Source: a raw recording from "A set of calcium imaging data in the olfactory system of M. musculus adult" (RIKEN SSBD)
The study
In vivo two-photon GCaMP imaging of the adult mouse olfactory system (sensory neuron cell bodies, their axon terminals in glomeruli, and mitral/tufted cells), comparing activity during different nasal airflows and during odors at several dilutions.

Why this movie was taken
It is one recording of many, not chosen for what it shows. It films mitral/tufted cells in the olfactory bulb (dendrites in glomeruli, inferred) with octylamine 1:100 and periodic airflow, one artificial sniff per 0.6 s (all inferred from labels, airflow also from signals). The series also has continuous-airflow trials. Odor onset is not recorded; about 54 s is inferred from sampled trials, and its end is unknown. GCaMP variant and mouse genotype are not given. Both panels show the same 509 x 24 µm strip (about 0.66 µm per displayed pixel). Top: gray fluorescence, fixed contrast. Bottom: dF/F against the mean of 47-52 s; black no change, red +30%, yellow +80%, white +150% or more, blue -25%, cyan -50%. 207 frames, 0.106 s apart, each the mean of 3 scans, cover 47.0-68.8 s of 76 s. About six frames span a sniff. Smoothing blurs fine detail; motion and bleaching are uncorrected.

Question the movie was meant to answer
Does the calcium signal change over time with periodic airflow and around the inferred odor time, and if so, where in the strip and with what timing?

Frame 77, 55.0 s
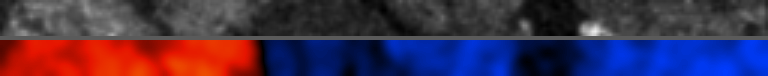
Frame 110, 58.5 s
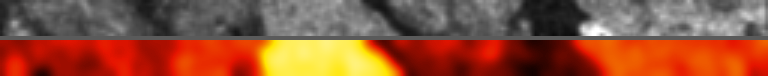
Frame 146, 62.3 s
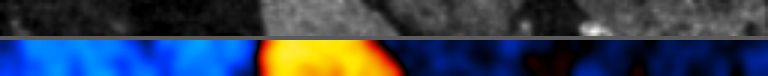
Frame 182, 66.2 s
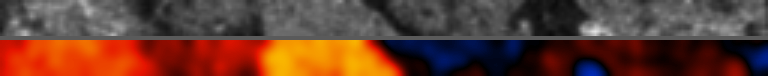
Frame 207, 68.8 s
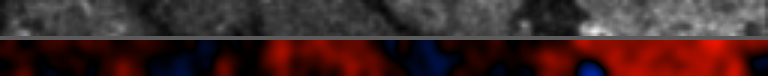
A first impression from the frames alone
The after-odor plateau fades slowly at first, then faster and faster, instead of decaying exponentially. Seen: after a step down near 61 s the central tuft holds at roughly +80-110% until about 63.5 s. Noted peaks then run about +73% at 66.1 s, +41% at 68.0 s and +24% at 68.7 s, so the loss per second grows (roughly 9, then 17, then over 20 points per second). The kymograph shows the same shape: nearly flat for over 2 s, then an ever steeper fade. Established: passive calcium clearance, or gradual washout of a stimulus read by an unsaturated indicator, should slow as it nears baseline. Inference: the mitral and tufted cells, or their glutamate input, may hold a self-sustaining state that collapses once drive falls below a threshold. A compressed indicator response could explain the flat early part, but less easily the continued acceleration at +40 to +24%. The last interval rests on two sniff peaks.

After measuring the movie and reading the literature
Odor after-glow fades faster and faster with sniffing
In one smell-processing unit of a mouse's brain, the calcium signal left after an odor fades slowly and then ever faster in 2 of 2 trials with sniff-like air pulses, but in 0 of 2 trials with continuous air, where it fades roughly steadily after a short delay; the cause is untested.

What could not be tested comes first. There is no odor, airflow or sensory-input trace, the excerpt stops at 68.8 s, and only two films per airflow exist here, with film number confounded with condition. The cause is therefore open.

What is seen: the central glomerulus responds strongly to odor drive that, judged from its neighbours, lasts from about 55 to 61 s. Afterwards, in 2 of 2 periodic-airflow films, its sniff-averaged signal falls ever faster: 6.8, 11.2 and 18.4 points per second by thirds in film 27, and 5.1, 9.6 and 16.5 in film 28. Exponentials fit badly. The curvature survives five choices of fit start. In 0 of 2 continuous-airflow films is there such sustained acceleration. There the signal has a slow first second, then falls at about 15-19 points per second and eases later; its overall curvature is mostly indistinguishable from zero. Display, sideways drift, single patches and background do not explain this. Neighbours rise while the centre falls, and another responder in the same films decelerates.

In both periodic films the after-signal follows each sniff, much more than before odor and at a later phase than during odor. It is thus not a purely tonic remnant. Residual odor sampled at each sniff would do this; so would raised excitability to airflow.

Two simple mechanisms were tested further. If pulsed air merely slowed odor clearance, one response ceiling and dose should serve all four films. They do not (AICc 169 against 116 for separate curves), and the fitted fall is narrower in periodic air, opposite to slower clearance. Inhibition borrowed from neighbouring traces plus exponential decay also fails in the periodic films. Indicator saturation alone is unlikely, because the same tuft went well above the plateau seconds earlier, and a ceiling at that level fits poorly.

A compressive response to lingering odor remains the leading account at about 0.35, now without quantitative support for its simplest form. The first reader's self-sustaining state is less likely, because continuous films lack the sustained acceleration, but pulses could sustain it, so it is not excluded.

Prolonged post-odor signals in mitral/tufted glomeruli are known; the nearest opened paper is PMC8059884. What is left as new is the accelerating shape and its difference between airflows in this one glomerulus. The source paper could not be opened and may show it.

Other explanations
A. Self-sustaining mitral/tufted state that runs down or collapses (about 0.15). For: 2 of 2 periodic films accelerate; simple clearance models with shared parameters fail. Against: 0 of 2 continuous films accelerate in a sustained way from a similar starting dF/F; the signal remains sniff-locked; the fall is spread over 4 s or more. Not excluded: sniff pulses could themselves sustain the state, and continuous films also start slowly for about 1 s. Needed tests: longer record, glutamate imaging, spikes.

B. Indicator saturation alone (about 0.05). Against: the tuft reached about +140-150% a few seconds earlier. With a ceiling of at least 150% and zero baseline, fits are poor in films 27 and 28 (RMSE 6.2, 7.1 v 3.4, 2.7).

C. Inhibition from rebounding neighbours added to exponential decay (about 0.15). One film's L1 or L2 trace as a stand-in for inhibition: no shared-parameter model fits (total RMSE 7.8-9.1). Fitted per film it helps the continuous films (2.4-3.7) but not the periodic ones (5.3-7.7). Unimaged inhibition remains possible.

D. Motion, focus, bleaching, display (about 0.05). Against: see observation details. Not fully closed: a bright spot dims 9% in film 27, though not in film 28.

E. Other or mixed causes, such as sensory adaptation recovery, state change, or trial order (about 0.25). Not testable here.

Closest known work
Nearest: PMC8059884 (opened, passages), glutamate imaging on mitral/tufted dendrites; some glomeruli show 'prolonged increases that returned slowly to baseline after odorant offset'. Same: prolonged post-odor signal in glomerular tufts. Left as new: the accelerating shape and its difference between pulsed and continuous air, neither seen in the passages read.

PMC13066794 (opened, passages): Thy1-GCaMP6f mitral/tufted glomeruli, persistent OFF responses inverted relative to ON. Different: population decoding, not decay shape.

PMC4219419 (opened, passages): mitral cells with slow rise and slow decay, and occasional off responses. Different: no sniff-resolved decay or airflow contrast.

PMC3027679 (opened, passages): nasal flow rate and bulb odor responses in rats. Different: the passages read give no post-odor decay.

Not opened, abstract openings only: PMC6597857 and PMC6826284.

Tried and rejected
Rejected: colour-scale distortion, duplicate frames and saturation, a single exponential, sideways drift and one patch dominating, dark-gap contamination, indicator ceiling at or above the observed peak, choice of fit start. Tried and failed: shared-parameter clearance models and neighbour-inhibition models. My earlier statement that slower clearance neatly predicts the difference is withdrawn. Also withdrawn: that continuous films reverse the curvature; with stricter errors it is mostly indistinguishable from zero. Method control: the same fit gives the right-hand responder R1 an opposite, decelerating decay in both periodic films (+1.62, +1.41 points/s2). Absolute brightness was not compared between conditions, as the field sits up to 12 px across and 8 px down differently.

